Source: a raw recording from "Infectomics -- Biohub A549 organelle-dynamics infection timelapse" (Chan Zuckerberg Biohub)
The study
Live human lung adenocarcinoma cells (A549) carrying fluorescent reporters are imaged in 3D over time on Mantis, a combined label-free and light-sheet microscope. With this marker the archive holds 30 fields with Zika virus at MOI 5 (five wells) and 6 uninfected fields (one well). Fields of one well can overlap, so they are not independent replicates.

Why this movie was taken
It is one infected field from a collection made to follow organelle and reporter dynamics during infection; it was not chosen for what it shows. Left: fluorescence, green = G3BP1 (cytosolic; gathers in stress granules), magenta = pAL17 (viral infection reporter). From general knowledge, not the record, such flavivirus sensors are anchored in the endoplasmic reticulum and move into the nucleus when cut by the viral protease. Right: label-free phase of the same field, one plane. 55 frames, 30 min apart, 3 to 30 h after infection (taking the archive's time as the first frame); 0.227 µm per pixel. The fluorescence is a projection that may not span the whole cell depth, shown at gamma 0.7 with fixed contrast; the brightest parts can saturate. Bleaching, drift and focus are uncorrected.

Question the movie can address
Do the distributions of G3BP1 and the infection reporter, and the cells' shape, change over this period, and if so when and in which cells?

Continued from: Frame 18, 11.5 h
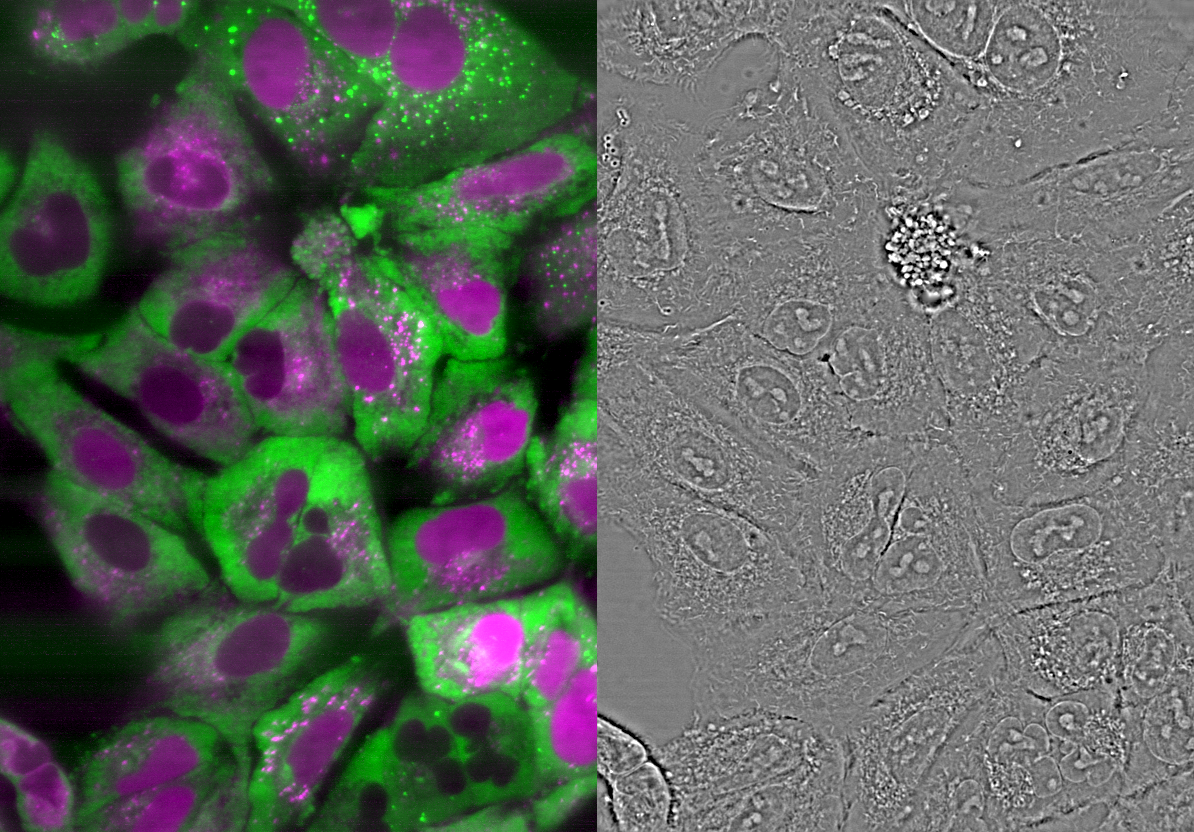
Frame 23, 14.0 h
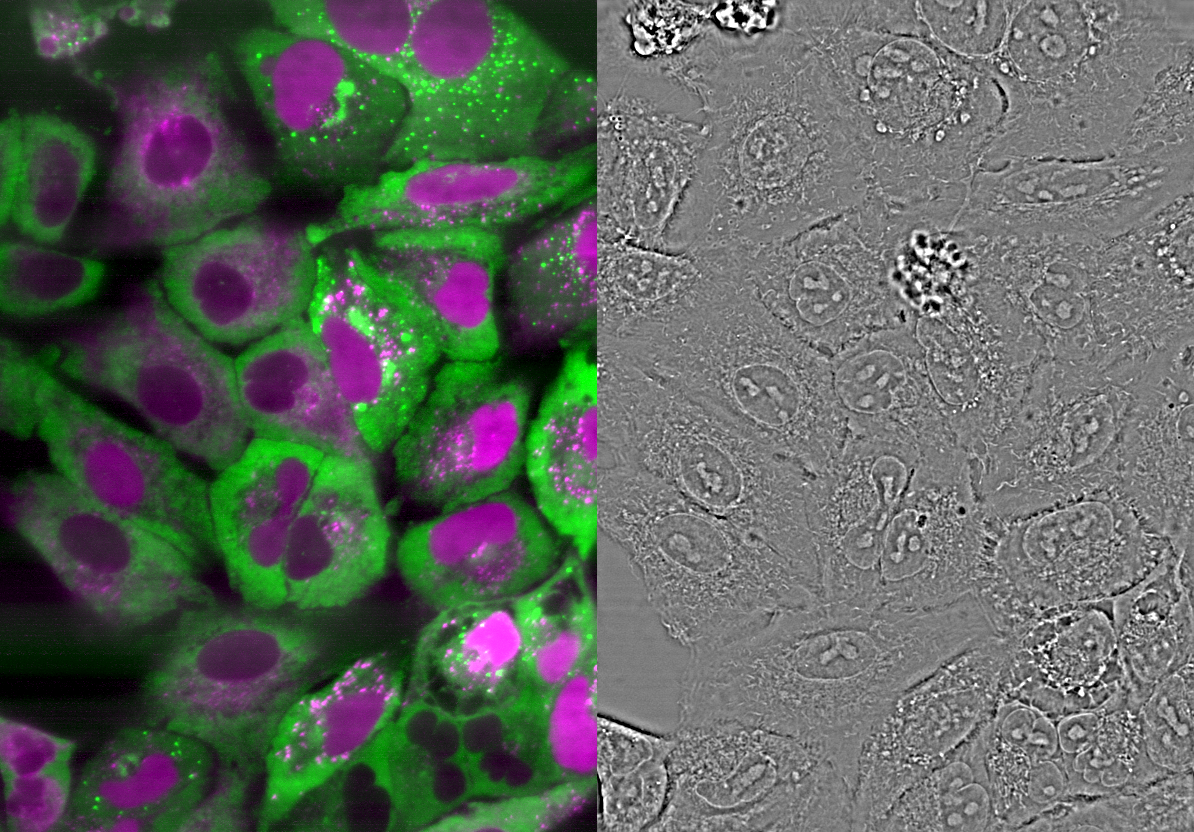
The cytoplasm of an infected cell is breaking up into spaces for the first time. The bright-nucleus daughter at the lower right is intact at 11.5 h, but at 12.0 h dark, vacuole-like spaces open along its edge while G3BP1 gathers into clumps; by 14.0 h it has lost much of its diffuse G3BP1. Its sister opens a first space at 13.5 h. ER-derived vacuolation is known in Zika infection (PMC6971992) and would fit, but ER is unlabelled.

Stress granules follow two courses that may track protease activity. In the right-hand cell of the central multinucleate pair, they appear at 12.5 h, persist through 13.5 h and are gone by 14.0 h, while its nucleus stays reporter-poor. In several cells with reporter-filled nuclei they last longer. The G3BP1-rich neighbour, whose nuclear reporter has more than doubled since 8 h, forms abundant granules by 13.5 h, and it and the binucleate cell's neighbour build a G3BP1-rich mass against the nucleus. Granules may be merging there, or G3BP1 may be joining viral replication sites: in fixed Zika-infected cells it overlaps viral double-stranded RNA (PMC6613768). Cleavage may prolong granules without being required to start them, though few cells support this.

The multinucleate cell at the upper left, granular since about 10 h, collapses into vesicles by 12.5 h, probably dying. Meanwhile, a reporter-poor left-edge cell rounds from 12.5 h and divides by 13.5 h.

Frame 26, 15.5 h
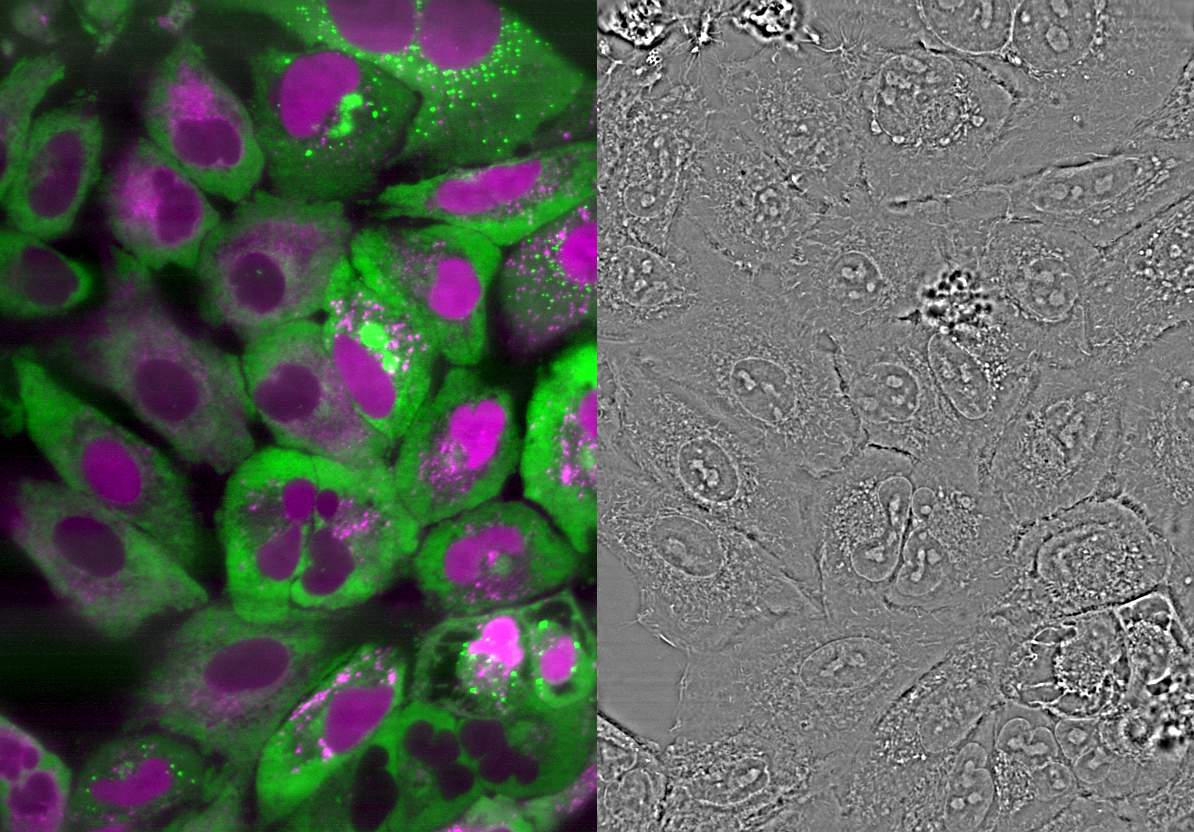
Cells with strong nuclear reporter are moving into late, damaging stages. At the lower right, an edge cell with a reporter-filled nucleus collapses into vesicles between 14.5 and 15.0 h, the first death here in a cell with clear sensor cleavage. Beside it, the vacuolated daughter's spaces enlarge until G3BP1 remains mainly in thin strands and puncta. Its sister now also has a clear space around a shrunken cell body, so both inherit the same course. ER swelling is plausible, but ER is unlabelled.

In the G3BP1-rich neighbour, scattered granules dwindle while a smooth, rounded body grows beside the nucleus. This favours coalescence of liquid-like condensates, although recruitment to viral replication sites is still possible. Just above the vacuolated cell, a nucleus becomes indented around a perinuclear zone, as Zika replication compartments can cause.

The upper-left cell rounds at 14.5 h and divides by 15.0 h; its daughters' nuclei stay reporter-poor, confirming that mitosis alone does not load the sensor.

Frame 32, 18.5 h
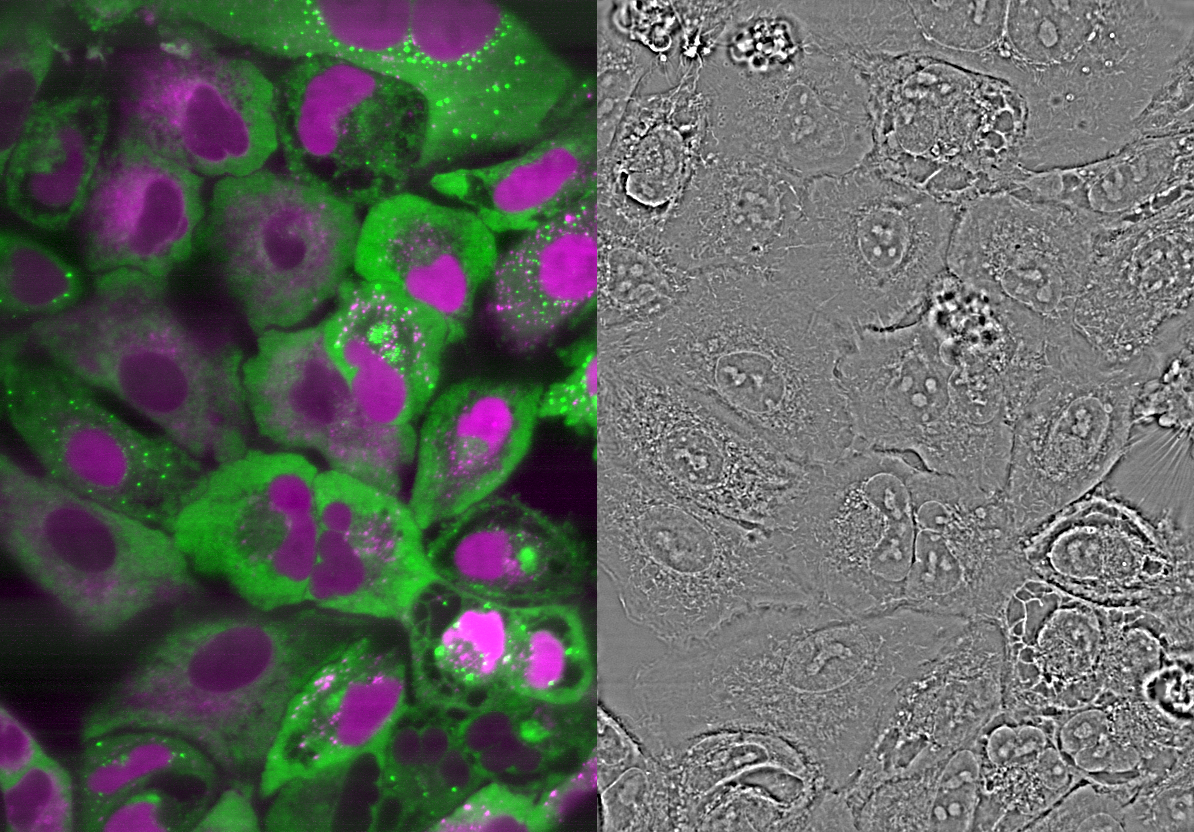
Vacuolation is spreading through the infected sheet, often with a rapid redistribution of G3BP1. The cell with the indented nucleus keeps smooth G3BP1 until 16.0 h, opens peripheral spaces at 16.5 h and shows bright granules at 17.0 h. These then dwindle as a compact G3BP1 body sharpens beside the nucleus and the cytosol thins to strands. The binucleate cell's neighbour takes a different route: vacuoles spread through it by 18.0 h while its juxtanuclear mass is still present, and the mass then disperses by 18.5 h, so losing the condensate did not open the spaces. ER swelling with water influx remains plausible.

Vacuolation is not always a one-way decline, as I had implied. The G3BP1-rich neighbour forms spaces and peripheral clumps at 17.0–17.5 h but loses them by 18.0 h, while its smooth body breaks into grains, so that body was not a stable endpoint.

A left-hand cell with a reporter-filled nucleus gains granules from 17.5 h, and the right-edge granular cell retracts by 18.5 h, leaving fibres. The two multilobed, reporter-poor daughters at the lower right also change: granules reappear at 16.5 h, then both vacuolate, and one builds a compact G3BP1 body, all with dark nuclei. Their low reporter expression may hide cleavage.

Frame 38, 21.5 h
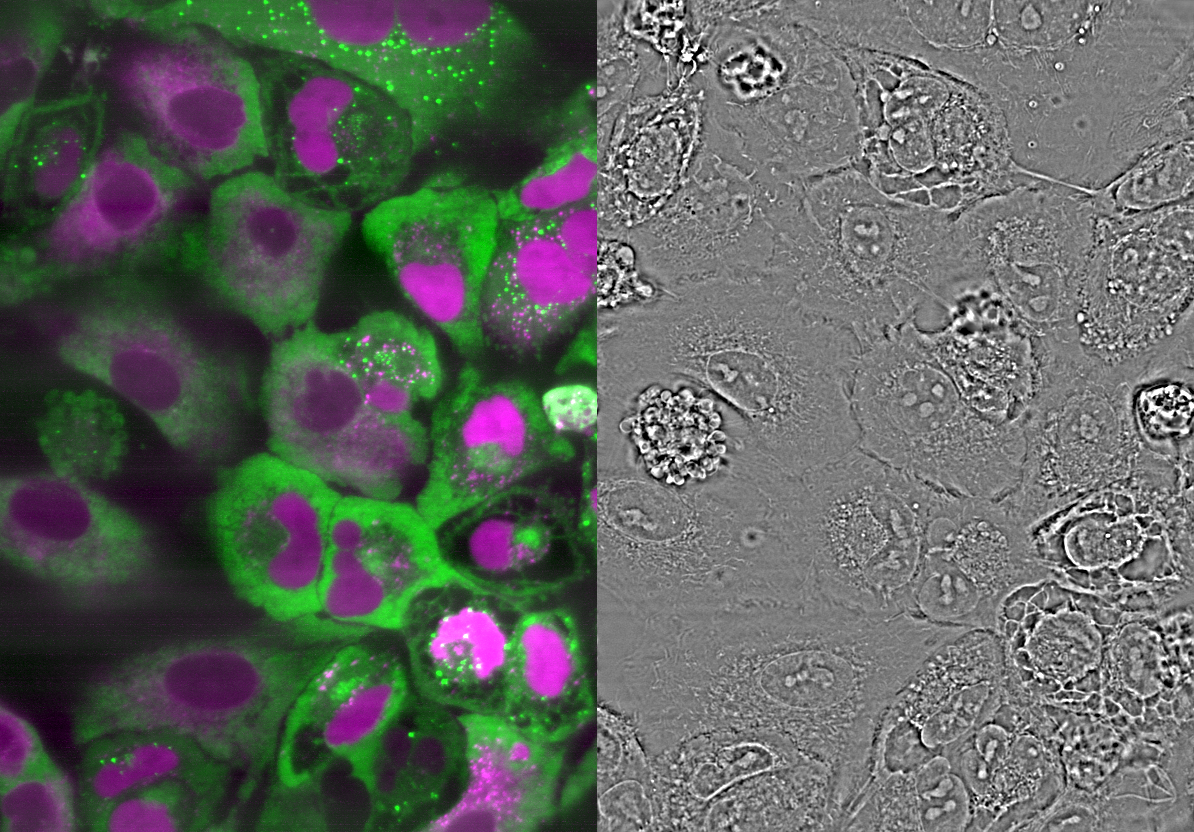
Infected-field cells are now dying in quick succession by rapid contraction, whether or not they had vacuolated or cleaved much sensor. The right-edge granular cell that retracted is a blebbed ball by 19.0 h, later a compact, bright remnant. One of the two reporter-poor, vacuolated daughters at the lower right, the one with a compact G3BP1 body, is still spread at 20.0 h but by 20.5 h is a blebbing cluster, and a reporter-rich cell fills its place. A vacuolated cell can therefore die abruptly, even with nuclei dark in the reporter channel. A left-edge cell with a few granules is blebbing by 21.0 h. The left-hand granular cell with the reporter-filled nucleus is still spread at 21.0 h, yet by 21.5 h is a sphere of blebs. That speed suggests apoptosis, but caspases are unlabelled.

The lower-right vacuolated daughters with bright nuclei and the nearby cell with the compact G3BP1 body stay attached throughout, so vacuolation can also persist for hours. Granules do not set a fixed countdown either: the binucleate cell still carries them after 13 h.

The G3BP1-rich neighbour declines: its nucleus rounds up by 20.5 h and by 21.5 h has shrunk to about a third of its 19.0 h area, roughly 150 to 50 µm², while diffuse G3BP1 falls. Its nuclear reporter stays about as bright, so nuclear condensation explains this better than leakage. The central multinucleate pair keeps smooth G3BP1, yet its nuclei now hold about two to three times the reporter of the cytoplasm beside them, so cleavage has probably reached it.

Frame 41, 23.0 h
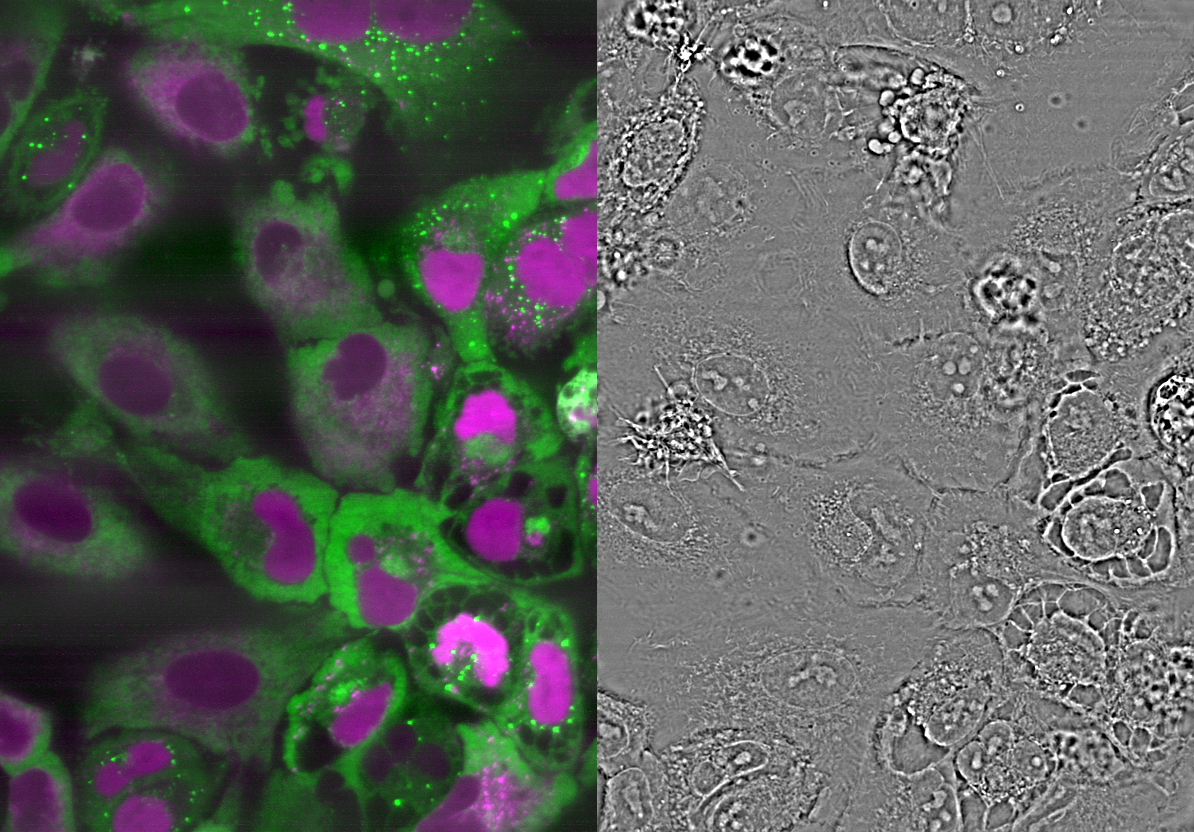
Another vacuolated cell dies, this time one with a reporter-filled nucleus. The binucleate cell's neighbour stays spread and vacuolated through 22.5 h, then by 23.0 h is a blebbing remnant with a shrunken nucleus. Vacuolation thus lasted about five hours before an abrupt collapse. The G3BP1-rich neighbour breaks into fragments by 22.0 h, and reporter-poor cells beside it spread into the space. The left-hand sphere of blebs fades in G3BP1 by 22.5 h while its shrivelled body remains in phase, suggesting its membrane ruptured and cytosol leaked out.

The two daughters of the first division, whose nuclei both filled with reporter in the first hours, now enter later stages differently. In the upper sister, G3BP1 is smooth through 22.5 h but in many granules by 23.0 h, so granules can form long after cleavage. The lower sister, with G3BP1 pooled in its nuclear indentation and the brighter nucleus of the two, opens peripheral vacuoles by 22.5 h without obvious scattered granules first. Granules are therefore probably not a required step toward vacuolation, and shared origin and shared cleavage do not fix which damage follows.

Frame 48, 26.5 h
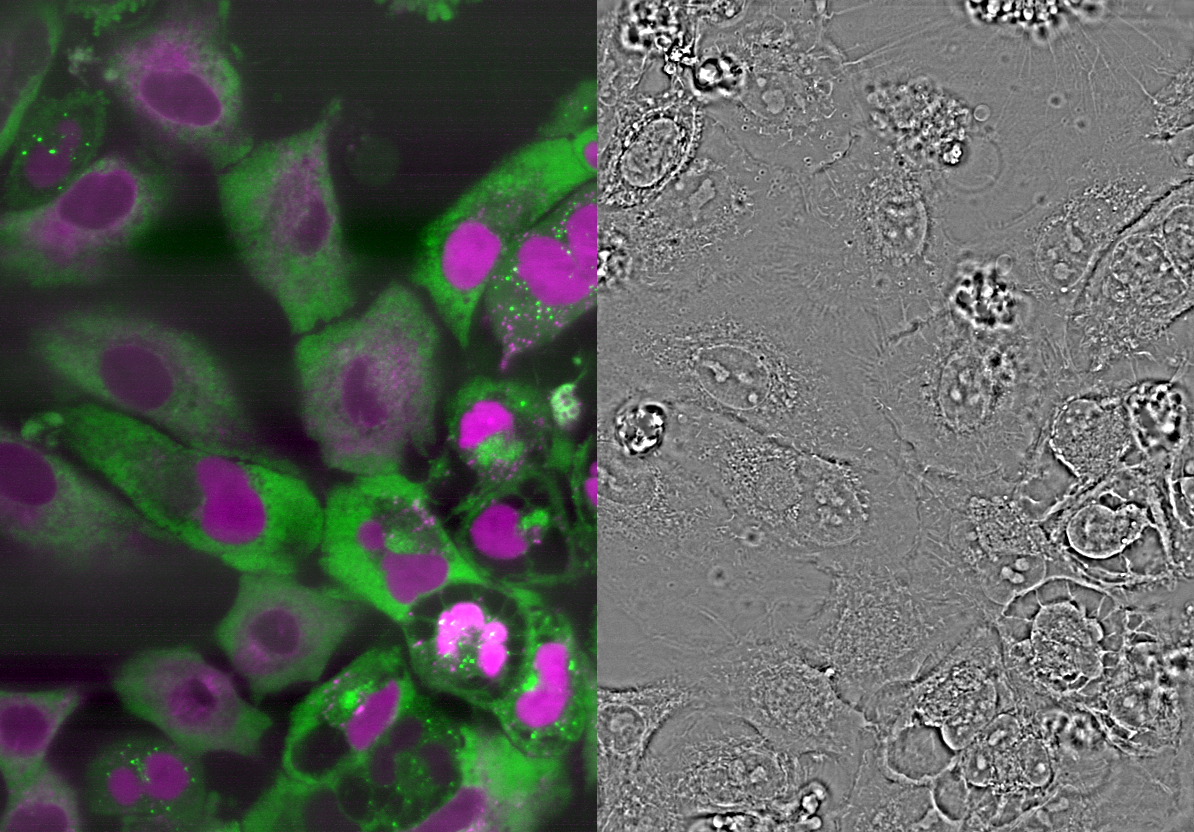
Infected cells again show that granules can be brief or long-lasting, whatever the nuclear reporter suggests. The upper-right cell with a reporter-filled nucleus keeps its granules through 24.0 h but has smooth G3BP1 by 25.0 h and remains spread, so protease activity does not necessarily prolong granules, as I had suggested. Translation may have resumed, though it is unmeasured. The binucleate cell, granular since 8.0 h, is still spread at 26.0 h, then by 26.5 h is a blebbing mass with retraction fibres, so 18 h of granules ended in abrupt contraction.

Its dead neighbour fades in both reporters by 25.5 h while its body and a pale balloon of membrane remain in phase, fitting late membrane rupture. The lower-right vacuolated daughter survives, but its nucleus becomes deeply lobed, perhaps squeezed by the perinuclear zone.

Meanwhile, a reporter-poor cell rounds at 26.0 h and becomes two daughters with dark nuclei by 26.5 h; it is probably uninfected or not yet making much protease.

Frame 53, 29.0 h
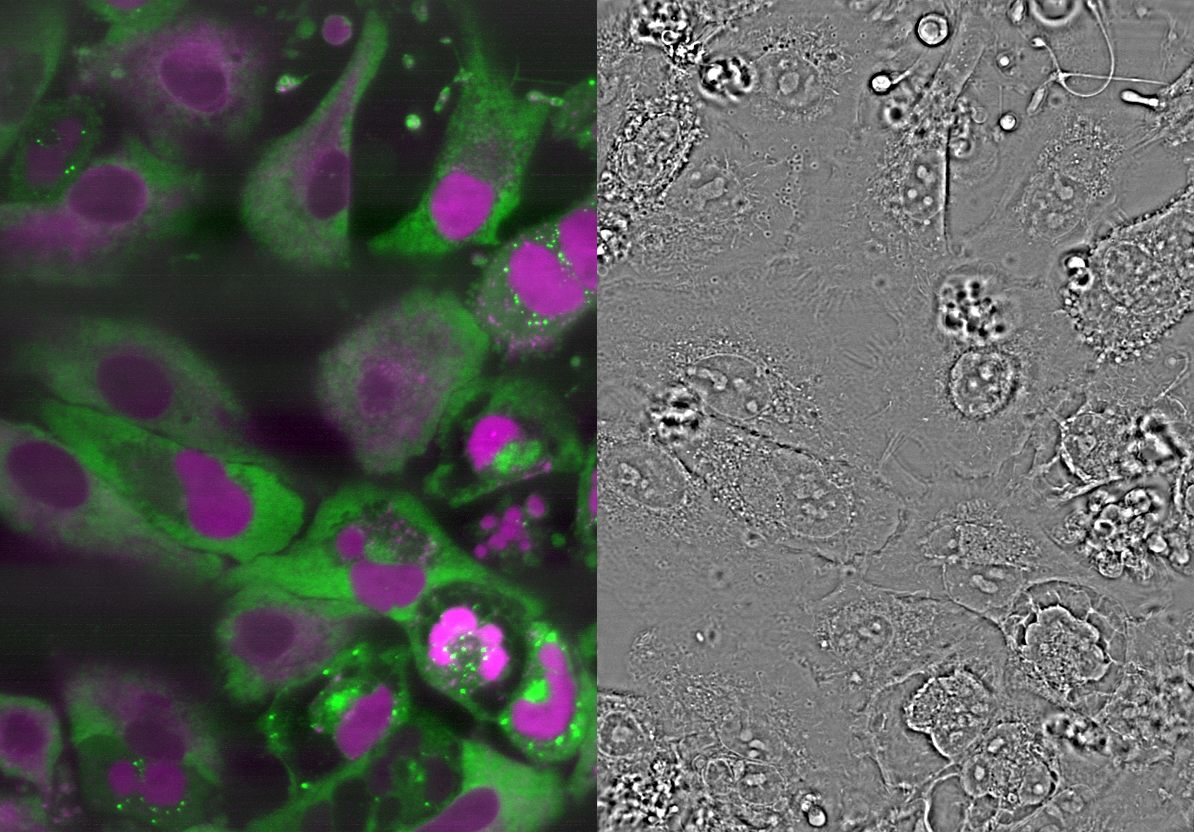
The long-vacuolated cell that had a compact G3BP1 body beside its nucleus now dies with clear apoptotic features. Its body shrinks by 27.5 h and only grains remain at 28.0 h. Then, between 28.5 and 29.0 h, its reporter-filled nucleus breaks into several globes, its thin G3BP1 strands disappear and it becomes a cluster of vesicles. Nuclear fragmentation makes apoptosis more convincing than membrane rupture alone. The condensate dispersed before death, perhaps as its RNA or protein contacts changed. The dead binucleate cell sends out beaded threads by 27.5 h and sheds membrane-bound pieces, resembling the apoptopodia that dismantle other dying cells.

The upper-central cell, with its reporter-poor nucleus, shows G3BP1 granules at 27.0 h and has lost them by 27.5 h before elongating away from its neighbour. Its brief stress response therefore needs neither visible cleavage nor commitment to death. The recently divided daughters re-spread with dark nuclei, while the lower-right crescent-nucleus cell gathers G3BP1 into its nuclear hollow.

